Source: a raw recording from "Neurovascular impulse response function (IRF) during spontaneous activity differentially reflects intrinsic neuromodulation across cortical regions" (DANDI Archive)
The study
The authors image the dorsal cortex of awake, head-fixed mice during spontaneous activity and test whether the coupling between neuronal activity and haemodynamics depends on neuromodulation. Pupil, whisking and body movement track arousal.

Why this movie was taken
It is one resting-state recording of many, with no stimulus, not chosen for what it shows. A female Thy1-jRGECO1a mouse with an implanted cannula is seen through a window over one hemisphere, anterior up. Three panels show the same field: left, population neuronal calcium (jRGECO1a); middle, norepinephrine (GRAB-NE); right, total haemoglobin (blood volume; dilating vessels brighten). Grey is relative to each pixel's clip median: brighter is more, darker less. Black to white: calcium -4.6 to +12.7% dF/F, GRAB -3.0 to +3.0% dF/F, haemoglobin -3.1 to +3.1 uM. The excerpt covers 54 s, 0.3 s per frame; in the middle and right panels every second frame is interpolated. Fluorescence was corrected for haemoglobin absorption, but vessel artefacts can remain; motion and bleaching were not corrected by the clip makers. Maps are smoothed; single cells are not resolved. Scale not recorded; the picture may be rotated or mirrored.

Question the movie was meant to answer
How do spontaneous calcium, norepinephrine and blood volume vary over the cortex, and how are they related in time and place?

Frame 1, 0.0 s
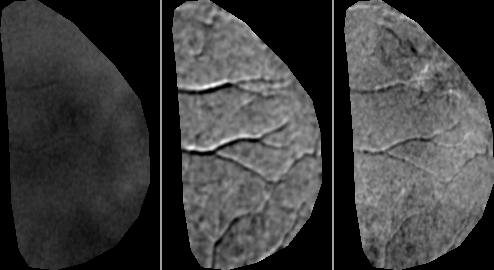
Across this hemisphere, three coupled systems are being followed: cortical neurons, the noradrenergic fibres that modulate them, and the vessels that supply them. In Thy1 lines, jRGECO1a is mainly in excitatory pyramidal cells, so its signal here reports summed spiking and dendritic calcium in local populations. Norepinephrine comes from locus coeruleus axons that branch widely over cortex, and GRAB-NE brightens when it binds the released transmitter. Active neurons and their neighbouring interneurons and astrocytes normally relax arteriolar smooth muscle, raising blood volume about a second or more later, whereas norepinephrine can constrict the same vessels through adrenergic receptors. With no stimulus, the recording asks how these influences combine as arousal drifts.

At the start the cortex is fairly quiet. Calcium lies near or just below its clip median, lowest in a central patch and toward the posterior margin and slightly higher laterally, so activity is regionally uneven but no strong event is under way. Norepinephrine is near its median and almost uniform across the parenchyma; the paired light and dark edges along the large vessels most likely reflect a small tissue shift, not release. Haemoglobin is also near median, with slightly less blood in anterior and posterior patches, and no widespread dilation is evident.

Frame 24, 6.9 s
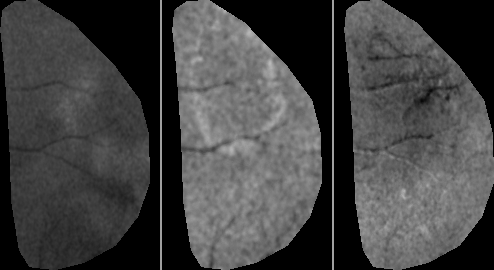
Local groups of cortical neurons fire in brief, shifting bursts while the vessels swing through a much broader cycle of emptying and filling. From 0.3 to 0.9 s calcium rises in posterior, posterolateral and then lateral patches, and blood volume reaches a low at 1.2 s. By 2.4 s blood volume has jumped across the hemisphere, least in central-medial tissue, before returning toward median by 3.0-3.6 s. The delay fits neurovascular coupling to the earlier bursts, but the extent of the swing suggests that a shared vascular or arousal-linked drive also contributes.

At 2.7 s central-medial neurons fire together for a single 0.3 s sample, with only a weak rise elsewhere. Blood volume had already peaked, so this burst cannot have caused the swing. Body movement averages 3.4 mV over 2-4 s, about twice the recording's median, so movement may have recruited these cells.

Blood volume falls again by 5.7 s, as calcium foci appear anterolaterally and posteriorly. By 6.9 s posterior blood volume has recovered, while anterior tissue and vessels remain depleted despite the earlier anterolateral burst, so local calcium alone does not predict it.

GRAB-NE shows no sustained rise. Its curved anterior band brightens when blood volume is low and darkens when it is high, so it is probably residual haemoglobin absorption; the posterior rise at 2.4 s remains ambiguous.

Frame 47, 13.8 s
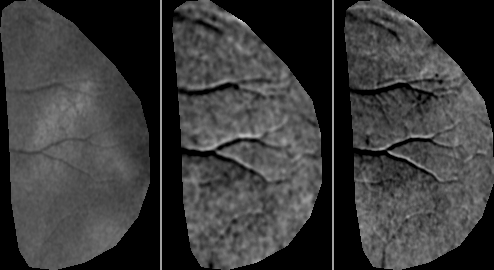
Cortical activity shifts from isolated bursts to a broader rise in excitability. At 7.8-8.1 s lateral populations fire strongly while medial central cortex falls quiet. That burst is gone by 8.4 s and most of cortex stays low to 12.3 s, a lull consistent with a shared pause in synaptic drive, broken at 10.8 s by a compact anterolateral focus that lasts about half a second. At 12.6 s two compact foci, central-medial and posterolateral, fire together, perhaps through long-range connections. By 13.8 s calcium is up over most of the hemisphere, most in a band between the two large vessels.

Blood volume follows this only loosely. It peaks at 7.8 s, just as the lateral burst develops and so too early to be a response to it, and dips at 8.4 s, most in central-medial tissue. It then stays near median until it rises by about 0.9 uM across the hemisphere at 12.0 s, during the lull. That rise is strongest anterolaterally, 1.2 s after the focus there, so local coupling probably adds to a shared drive. Blood volume is low again at 13.8 s, too early for a response to the new activity.

GRAB-NE shows no release accompanying the calcium rise. It falls about 1.2% below median at 12.0 s as blood volume rises, and is low again at 13.8 s, when strong paired vessel edges indicate tissue displacement, so both decreases are uncertain.

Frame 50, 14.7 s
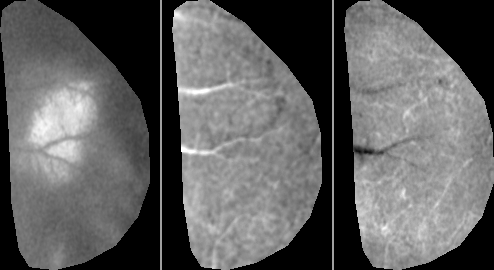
Pyramidal neurons in central-medial cortex abruptly fire together, on top of a weaker rise across the hemisphere. The band already active at 13.8 s was the start of this burst: it stays modest at 14.1 s, surges by 14.4 s and reaches almost 9% above median at 14.7 s, against 2-3% elsewhere, spilling posteriorly across the branching vessel. Posterior cortex joins briefly at 14.4 s. The fairly sharp edges of the patch suggest recruitment of a cortical area or adjoining areas, by thalamic input and local recurrent excitation, within a wider rise in drive. Body movement averages 4.4 mV over 14-16 s, about three times the recording's median, so movement-related input is likely. The site is compatible with limb sensorimotor cortex, but that identity is a guess, and the two-second average cannot show whether movement or firing came first.

Blood volume recovers across the hemisphere, with no focal increase matching the active patch, while the more posterior large vessel still reads low. This broad recovery probably reflects tissue resettling plus shared vascular drive; the local response may be yet to come.

GRAB-NE goes from about 1% below median to 0.7% above it by 14.4 s, over most of the parenchyma and together with the burst. Arousal-linked release is plausible, but motion and the bright residual vessel signal leave it unproven.

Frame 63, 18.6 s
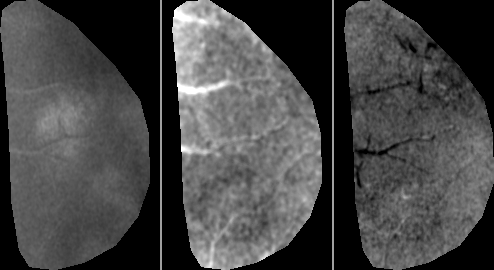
The same central-medial population switches repeatedly between firing and silence. Its burst is over by 15.3 s, when calcium is lowest posterolaterally. It fires again at 15.6-15.9 s within almost the same outline, more weakly at 17.1 s, and again from 18.6 s, with calcium near or below median between. This fixed territory suggests recurrently connected cells recruited by repeated input, perhaps from the thalamus or limbs.

A branching vessel, probably a pial arteriole, along the patch's lateral side gains blood by 15.0 s and still reads full at 16.2 s, from about a second after the burst began, and the tissue of the patch holds more blood than its surroundings. This fits neurovascular coupling, though posterior vessels fill too. By 18.6 s blood volume is low widely, with depleted anterolateral branches; constriction or a shared fall in pressure could do this.

GRAB-NE rises broadly at 15.6 s, to about 1.2% above median and by a similar amount in every region, together with the second burst. Blood volume is near median then, so absorption explains this poorly and norepinephrine release is plausible. It is 0.9% below median by 16.8 s, and displacement edges at 15.6, 16.8 and 18.0 s add doubt. The anterior rise at 18.6 s, with its bright vessels, mirrors low haemoglobin.

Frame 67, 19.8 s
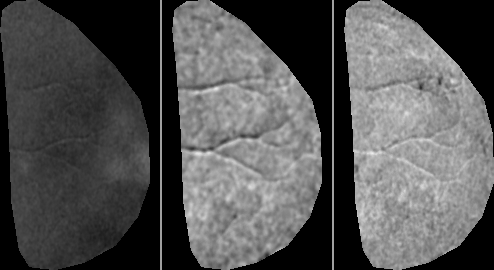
The central-medial population fires another short, synchronised burst, and the network then falls silent together. The weak signal at 18.6 s was this burst's onset. By 18.9 s pyramidal cells fill the familiar territory and spill posteriorly, while a separate posterolateral group fires with them, as at 12.6 s. This repeated pairing suggests shared input or long-range connections. Firing wanes by 19.2 s and is gone by 19.5 s, leaving only weak lateral activity at 19.8 s. Inhibition or withdrawn input could end it this quickly.

Blood volume recovers across the hemisphere by 19.8 s. The rise is already under way at 19.2 s, too early and broad to be only a response to this burst, so shared vascular drive probably contributes. Slightly greater filling between the two large vessels at 19.8 s fits local coupling in time and place.

GRAB-NE's bright vessels reverse as blood refills them, supporting residual absorption. Its later parenchymal rise accompanies higher blood volume, so absorption explains it less easily, but displacement edges leave release unproven.

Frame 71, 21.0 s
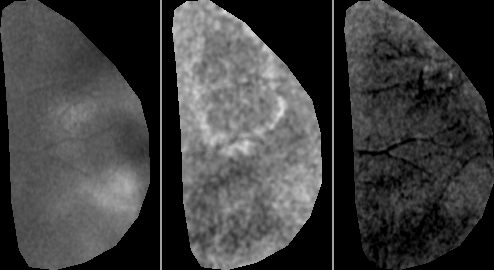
Blood drains from the whole hemisphere within about a second while neurons are quiet, then two cortical populations start firing again. Blood volume falls steadily from 20.1 to 21.0 s, most in posterior tissue and large vessels. Less vasodilator drive after the 19.5 s silence could contribute, but so fast and wide a fall suggests a shared vascular cause, perhaps constriction upstream or a pressure change emptying veins. Tissue around the posterolateral site loses less blood, possibly a lasting local response to its earlier firing, but the central-medial site empties as much as the hemisphere average.

Posterolateral neurons fire modestly at 20.1 s, pause at 20.4 s, then form a compact focus at 20.7 s that broadens by 21.0 s, when the central-medial population joins. Their pairing recurs, but here the posterolateral group leads, arguing against strictly simultaneous input.

GRAB-NE's anterior ring brightens as blood falls, as residual absorption predicts. Posterior parenchyma darkens with blood loss, so uneven correction could also explain the earlier parenchymal rise at 19.8 s; release or its withdrawal remains unproven.

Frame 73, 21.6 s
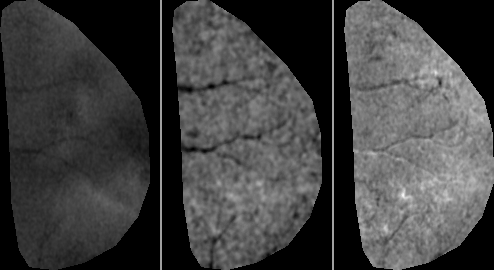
The paired burst ends almost as soon as it forms. By 21.3 s central-medial neurons have stopped firing and calcium is low across the hemisphere. The posterolateral group keeps only a weak band, still faintly present at 21.6 s. It led this burst and outlasts its partner, so the two populations are linked but probably have separate drives. Withdrawn input or inhibition could stop the firing.

Blood refills the whole hemisphere by 21.6 s, laterally and posteriorly above median, with no central-medial focus. Reversing this broadly within 0.6 s is fast for arteriolar smooth muscle responding to local firing, so a shared pressure change, movement or undersampled breathing is more likely. That weakens upstream constriction as my explanation for the preceding drain.

GRAB-NE's anterior ring fades as blood returns and its large vessels darken, again fitting residual absorption. The parenchyma shows no clear norepinephrine release.

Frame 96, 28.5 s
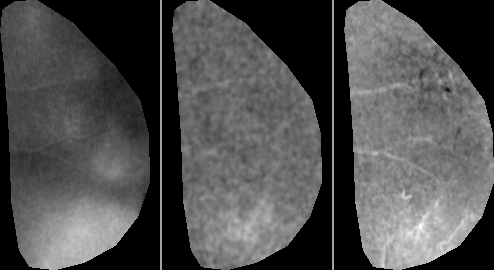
Posterior pyramidal cells, probably in visual cortex, fire two large bursts, and this time local blood volume follows. Calcium is fairly even at 22.8 s; a compact posterolateral group then fires at 23.1-23.4 s and central cortex falls quiet. Anteromedial and lateral populations fire from 24.3 to 25.2 s while central cortex stays silent, and an anterolateral focus follows at 26.4-27.0 s. Posterior-margin cells fire at 27.0-27.3 s, fall quiet within 0.3 s, and at 28.5 s fire again over much of posterior cortex, with a smaller posterolateral group active.

Blood volume is high at 22.8 s, collapses hemisphere-wide at 24.0 s without matching neural change, and recovers by 25.2 s, so shared vascular drive or a pressure change still dominates. Local coupling shows on top of it: lateral tissue and vessels fill at 25.2 s and stay full at 26.1 s after their neurons quieten, and posterior tissue holds 2.1 uM above median at 28.2 s, against 0.9 uM overall, about a second after the first posterior burst and before the second.

GRAB-NE's ring again inverts with haemoglobin. Its faint posterior rise at 28.2-28.5 s overlaps both calcium and blood, so local release is possible, but overcorrection is equally plausible.

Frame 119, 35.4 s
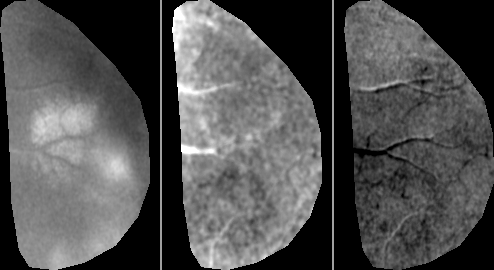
Most of the hemisphere joins one near-synchronous burst, led by the central-medial and posterolateral populations, then lulls before both return. At 29.1 s both groups rise about 7% and the rest of cortex about 4%; central-medial cells go on firing to 29.7 s after their partner fades. Body movement averages 3.1 mV over 28-30 s, twice the recording's median. After quiet at 30.9 s, posterolateral neurons fire alone at 32.7-33.0 s, supporting partly separate drives. By 35.1-35.4 s both groups fire amid another broad rise. The central-medial patch resolves into adjoining lobes, perhaps limb sensorimotor subfields, crossed by shadowing vessels.

Blood volume is below median during the first burst and rises to 1.5 uM above it at 30.0 s, filling central branching vessels about a second after the burst, and lateral vessels fill at 34.2 s about a second after posterolateral firing, though both rises are hemisphere-wide. It collapses by 35.4 s, too soon for any response to the firing that has just begun.

GRAB-NE brightens by about 1.7% in every region at 29.4 s and is back at median by 30.0 s. The tissue is little displaced and blood only slightly depleted, so release is plausible. However, in another mouse a GRAB variant unable to bind norepinephrine brightens by up to 1.9% during movement, so this rise does not prove it. The anteromedial rise at 35.4 s is smaller on average, and its bright vessels mirror blood loss.

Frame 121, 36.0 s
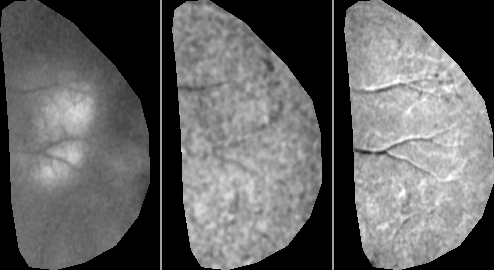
The firing narrows from a hemisphere-wide rise to the central-medial territory, whose subfields now take turns. By 35.7 s the posterolateral group no longer stands out and calcium has fallen elsewhere, again showing that the two groups can separate. Within the territory, activity moves from the medial part of the anterior lobe to its lateral part, then by 36.0 s strengthens in two lobes beside the branching vessel. Neighbouring limb or trunk sensorimotor subfields recruited in sequence would produce this. Body movement averages 4.3 mV over 34-36 s, nearly three times the recording's median, which supports a link to movement, though the identities are a guess.

Blood volume swings from depleted to above median across the hemisphere in 0.6 s, filling distal branches far from the active cells. This is too broad and fast to be mainly local coupling, so a shared pressure change or movement again seems likelier.

GRAB-NE's anteromedial rise disappears as its large vessels darken, while posterior tissue brightens with refilling. Such rapid regional reversal in step with blood fits uneven correction or motion better than release at 35.4 s, and weakens adrenergic constriction as the cause of the depletion then. Averaged over the hemisphere, GRAB-NE still stays about 0.5% above median, so a small broad release remains possible.

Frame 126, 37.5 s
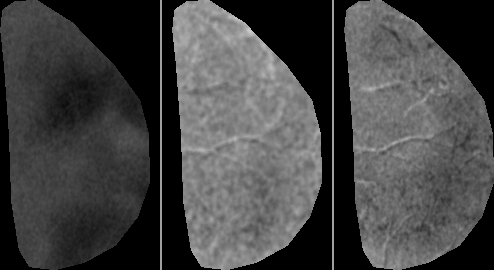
The central-medial burst collapses, and the cells that drove it become some of the quietest in cortex. By 36.3 s firing has weakened and extends in a band toward the anterolateral margin. The lobes are almost silent by 36.9 s, while a small anterolateral focus fires until 37.2 s. At 37.5 s calcium is lowest around the recently active anterior lobe and in posterior cortex, with only weak lateral activity left. Inhibition or adaptation after the burst could silence that lobe, but the posterior lull suggests withdrawal of shared drive too.

Blood volume peaks across the hemisphere at 36.6 s, then drains below median, most posteriorly and laterally. The branching vessel beside the patch and the large vessels stay relatively full, and tissue between them loses less, so a local response to the burst probably persists within a shared vascular swing.

GRAB-NE's ring darkens at the blood peak, again fitting absorption. Its hemisphere average behaves differently: it stays 0.4-0.7% above median from 36.3 to 37.2 s while blood rises and drains, in the seconds after the burst and movement. Absorption explains that average poorly, but it is small and displacement edges at 37.2 s leave release unproven.

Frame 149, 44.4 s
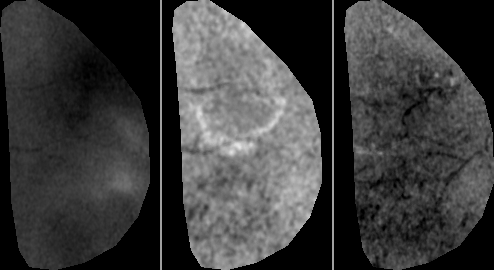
The central-medial population fires repeatedly, then activity moves laterally as the whole hemisphere loses blood. The lobe that was silent at 37.5 s fires by 38.4 s, so its suppression lasted about a second. A posterolateral focus at 39.3 s and weak central-medial firing at 39.9-40.8 s lead to a strong burst at 41.4 s, nearly 8% above median in the lobes and over 3% elsewhere. Weaker central-medial firing continues to 42.6 s. From 43.5 to 44.1 s the posterolateral group fires strongly while central cortex falls quiet, leaving two lateral foci at 44.4 s.

Blood volume recovers from a trough at 38.4 s to well above median at 39.0 s, then collapses by 43.8 s. Lateral and posterolateral tissue is already low at 42.0 s, while central-medial tissue stays slightly full to 42.6 s, as coupling to the 41.4 s burst predicts. By 44.4 s the branching vessel and distal branches are most depleted, which fits constriction, although a pressure change remains possible.

GRAB-NE jumps from below median to about 1.4% above it by 41.4 s, in all regions and together with the burst, then declines over about two seconds. Blood is near median and the ring inconspicuous, so simple absorption explains this poorly. Norepinephrine release followed by constriction is plausible, because blood bottoms out about 2.4 s later. Body movement (3.5 mV over 40-42 s) and displacement edges at 40.8, 41.4 and 43.2 s leave movement as an alternative.

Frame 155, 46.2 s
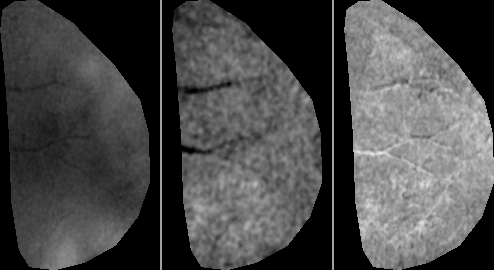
Blood returns to the cortex unevenly: posterior and posterolateral tissue refills first, while anterolateral branches lose more blood before recovering. Posterolateral tissue is back at median by 45.0 s, and the posterior large vessel and its branches fill by 45.6 s, just as the anterolateral branches look emptiest. By 46.2 s blood volume is above median across the hemisphere. A single pressure change would hardly produce this staggering. The order matches recent firing: posterolateral and posterior-margin neurons were active at 43.5-44.1 s, about a second before their tissue refilled, whereas anterolateral neurons were nearly silent from 44.4 to 45.6 s. Local coupling on top of a shared recovery therefore explains it at least as well as regional arteriolar constriction.

The lateral foci shrink at 44.7 s and fade. Anterolateral and posterior-margin groups are active by 46.2 s while central cortex is quiet, too late to have started the refilling.

GRAB-NE rises to about 0.8% above median at 45.0 s, then falls below median by 46.2 s. Norepinephrine clearance releasing arterioles would fit, but the ring vanishes just as anterior blood returns, and posterior tissue brightens with refilling at 45.0 s. Regionally uneven absorption correction therefore remains a strong alternative.

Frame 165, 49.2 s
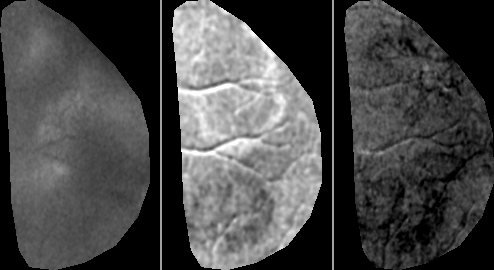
Blood leaves the cortex in stages, beginning in distal branches, which fits regional arteriolar constriction better than one pressure change. After peaking at 46.8 s, blood volume is near median by 47.7 s. Anterolateral and posterolateral branches empty first, from 48.3 s, and the depletion is hemisphere-wide by 49.2 s. It is deepest posteriorly and laterally and shallower in anterior and central-medial tissue, the latter probably through coupling to bursts there.

Those bursts again paired the central-medial lobes with the posterolateral group at 46.8 s, narrowed toward the posterior lobe by 47.1 s, and flared in the anterior lobe at 48.0 s. Posterolateral and anterolateral foci fire briefly at 48.3-48.6 s while vessels near them empty; that firing is too recent to have dilated them. By 49.2 s calcium is modestly raised widely, with anteromedial and central-medial foci, suggesting arousal.

GRAB-NE stays near median until 48.6 s, then rises widely by 49.2 s. Norepinephrine release may deepen the constriction, but the visible rise follows its onset, so it did not start it. Bright vessels, the returning ring and a dark posterior patch where blood loss is greatest point to uneven absorption correction, and displacement edges suggest movement.

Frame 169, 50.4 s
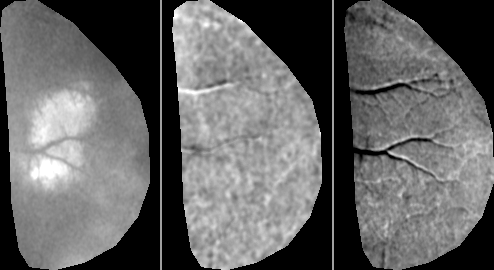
The central-medial population builds its strongest burst so far from a single leading lobe. By 49.5 s the brief widespread calcium rise has subsided and only posterior-lobe neurons stay weakly active. These strengthen at 49.8 s as the anterior lobe and posterolateral partner join. By 50.4 s both lobes surge to about 10% above median and calcium is raised widely. This stepwise build-up fits recurrent recruitment or growing sensorimotor input. Body movement averages 6.0 mV over 50-52 s, four times the recording's median, so the burst probably belongs to a bout of movement.

Blood volume has largely recovered by 49.8 s, before the surge, so a shared relaxation or pressure rise better explains it than coupling to this burst. Distal branches are fuller at 50.4 s, but no focal filling matches the active lobes yet.

GRAB-NE climbs to about 1.5% above median at 49.8 s, now including posterior parenchyma, although blood has returned and the ring has faded. Simple absorption explains this poorly, so release about half a second before the surge, as part of arousal around the movement, is plausible. GRAB-NE declines to 0.9% by 50.4 s, and displacement edges at 49.2 and 49.8 s leave release unproven.

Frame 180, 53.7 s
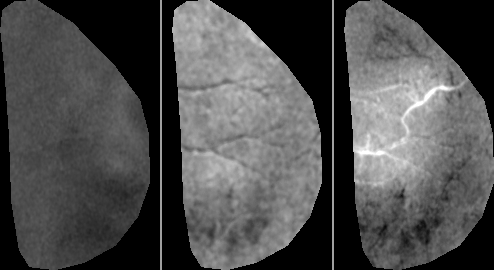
The longest central-medial burst in this recording draws a focal rise in blood volume, the clearest neurovascular coupling so far. Pyramidal cells in both lobes stay about 12% above median from 51.0 to 52.5 s during the strongest recorded body movement, while the posterolateral partner peaks at 51.6 s and fades by 52.2 s. Firing falls by half by 52.8 s, posterior cortex is below median by 53.1 s, and the lobes are back near median by 53.7 s. Inhibition or withdrawn thalamic drive could end it.

Tissue within the lobes and a winding vessel from the lateral margin, probably a pial arteriole, both start to fill by 51.0 s, within about a second of the surge, are clearly full by 51.6 s and peak at 52.8 s, outlasting the firing. Filling beyond the lobes is consistent with dilation conducted upstream along the endothelium, known elsewhere in cortex (PMC7935492), though the 0.6 s sampling cannot show its direction. Posterior blood volume stays near median to 52.8 s and falls only as central filling begins to subside.

GRAB-NE is still 1.2% above median at 51.6 s, in tissue little displaced at that moment, then declines. The active tissue stays brighter as it holds blood and posterior tissue darkens as it empties. Broad arousal-linked release is possible, but overcorrected haemoglobin absorption explains the late regional pattern at least as well.

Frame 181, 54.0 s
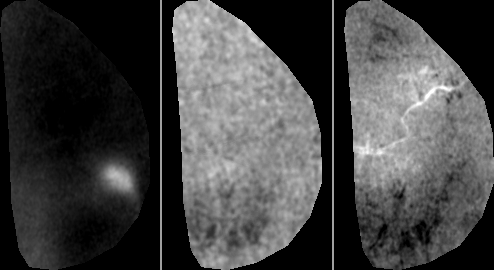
Most of the cortex drops into deep quiet while one posterolateral population fires alone. In this final sample calcium falls far below median over most of the hemisphere, lowest around the recently active central-medial lobes, consistent with adaptation or inhibition after their long burst. The breadth also suggests lost shared drive, though one sample cannot show that the quiet lasts. A compact posterolateral group surges within 0.3 s, probably from focal sensory input, perhaps the whiskers, again without its central-medial partner.

Blood volume still reflects the earlier burst: the winding arteriole stays full but looks thinner, the medial vessels partly empty, and posterior tissue is more depleted than at any time since 49.2 s. Central dilation is therefore ebbing over about a second, and posterior tissue empties as it does. The posterior fall follows that region's own drop in firing, so reduced local drive may contribute. The new focus has no matching filling yet, as expected from the coupling delay.

GRAB-NE's dark vessels fade as the tissue probably resettles, while its dark posterior patch still tracks blood loss. Neither shows norepinephrine release.

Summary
Cortical pyramidal populations fire in local bursts on top of a shared rise and fall, and vasodilator signals from active tissue act on vessels that also follow shared vascular drives. Central-medial neurons burst repeatedly within a nearly fixed territory (14.4, 15.6, 18.9, 29.1, 35.4, 41.4 and 50.4-52.5 s), often with a posterolateral partner. The strongest of these bursts fall in two-second periods when body movement is two to four times the recording's median. The posterolateral group also fires alone, at 33.0, 43.5 and 54.0 s. Lateral, anterolateral and posterior populations take turns, with large posterior bursts at 27.3 and 28.5 s. Many bursts end within about 0.3-0.6 s, consistent with inhibition or withdrawn input.

Blood volume mostly swings across the whole hemisphere, for example down at 24.0, 35.4 and 43.8 s and up at 22.2, 36.6 and 39.0 s. Local coupling emerges on top, most clearly when the longest burst fills the active lobes and a winding vessel, probably an arteriole, from 51.0 to 52.8 s. Both still hold extra blood at 54.0 s, after firing has stopped. GRAB-NE shows broad rises with the bursts (15.6, 29.4, 41.4 and 49.2-51.6 s), but none is secure as norepinephrine release.

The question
The movie answers this partly. About three-quarters of the variation in both calcium and blood volume is shared across the hemisphere, yet the two shared signals are only weakly related. Once the shared parts are removed, local blood volume follows local calcium best about 1.2 s later (typical correlation 0.43), and the same delay appears in other recordings from this mouse. At 35.4 s, for example, firing begins during a hemisphere-wide depletion, but the active patch holds more blood than its surroundings a second later. Calcium therefore predicts where blood goes better than how much the whole hemisphere holds.

GRAB-NE rises and falls with hemisphere-wide calcium (correlation 0.57 with no delay, still 0.35 at 1.8 s) and with pupil size, and these averages are not explained by total haemoglobin or tissue displacement. That is what arousal-linked release would look like. Regional patterns are less trustworthy: a fixed anterior ring always inverts with blood volume, and posterior tissue brightens with it. In another mouse, a GRAB variant unable to bind norepinephrine also brightens by up to 1.9% during movement and pupil dilation, and plain GFP fluorescence changes by about 1% at locomotion onset (PMC12119086). Release is thus plausible but unproven. Blood volume shows no consistent fall after GRAB-NE rises in this clip, despite single sequences such as 41.4-43.8 s, so it does not demonstrate adrenergic constriction.

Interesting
1. The central-medial territory resolves into lobes that fire together or in turn (35.4-36.0 s) and follows body movement, while the posterolateral group can lead, join or fire alone. They may be limb or trunk subfields and a whisker-related area with partly separate inputs. The pattern is clear, the identities are a guess; sensory mapping with limb and whisker tracking would test them.

2. The winding vessel fills out toward the lateral margin, beyond the active lobes, suggesting upstream conducted dilation. Confidence is moderate, from one event sampled every 0.6 s, in which vessel and tissue fill together. Measuring arteriole diameter along its length with two-photon imaging, and disrupting endothelial conduction, would test this.

3. Posterior tissue loses blood only from 53.4 s, as central filling ebbs and after posterior firing has dropped. Reduced local drive fits this timing; constriction that redistributes blood to active areas, proposed for norepinephrine (PMC10923894), or diversion of flow would be expected while the centre fills. The depletion is clear, its cause uncertain. Event-averaged flow measurements, with focal optogenetic activation and adrenergic blockade, would separate them.

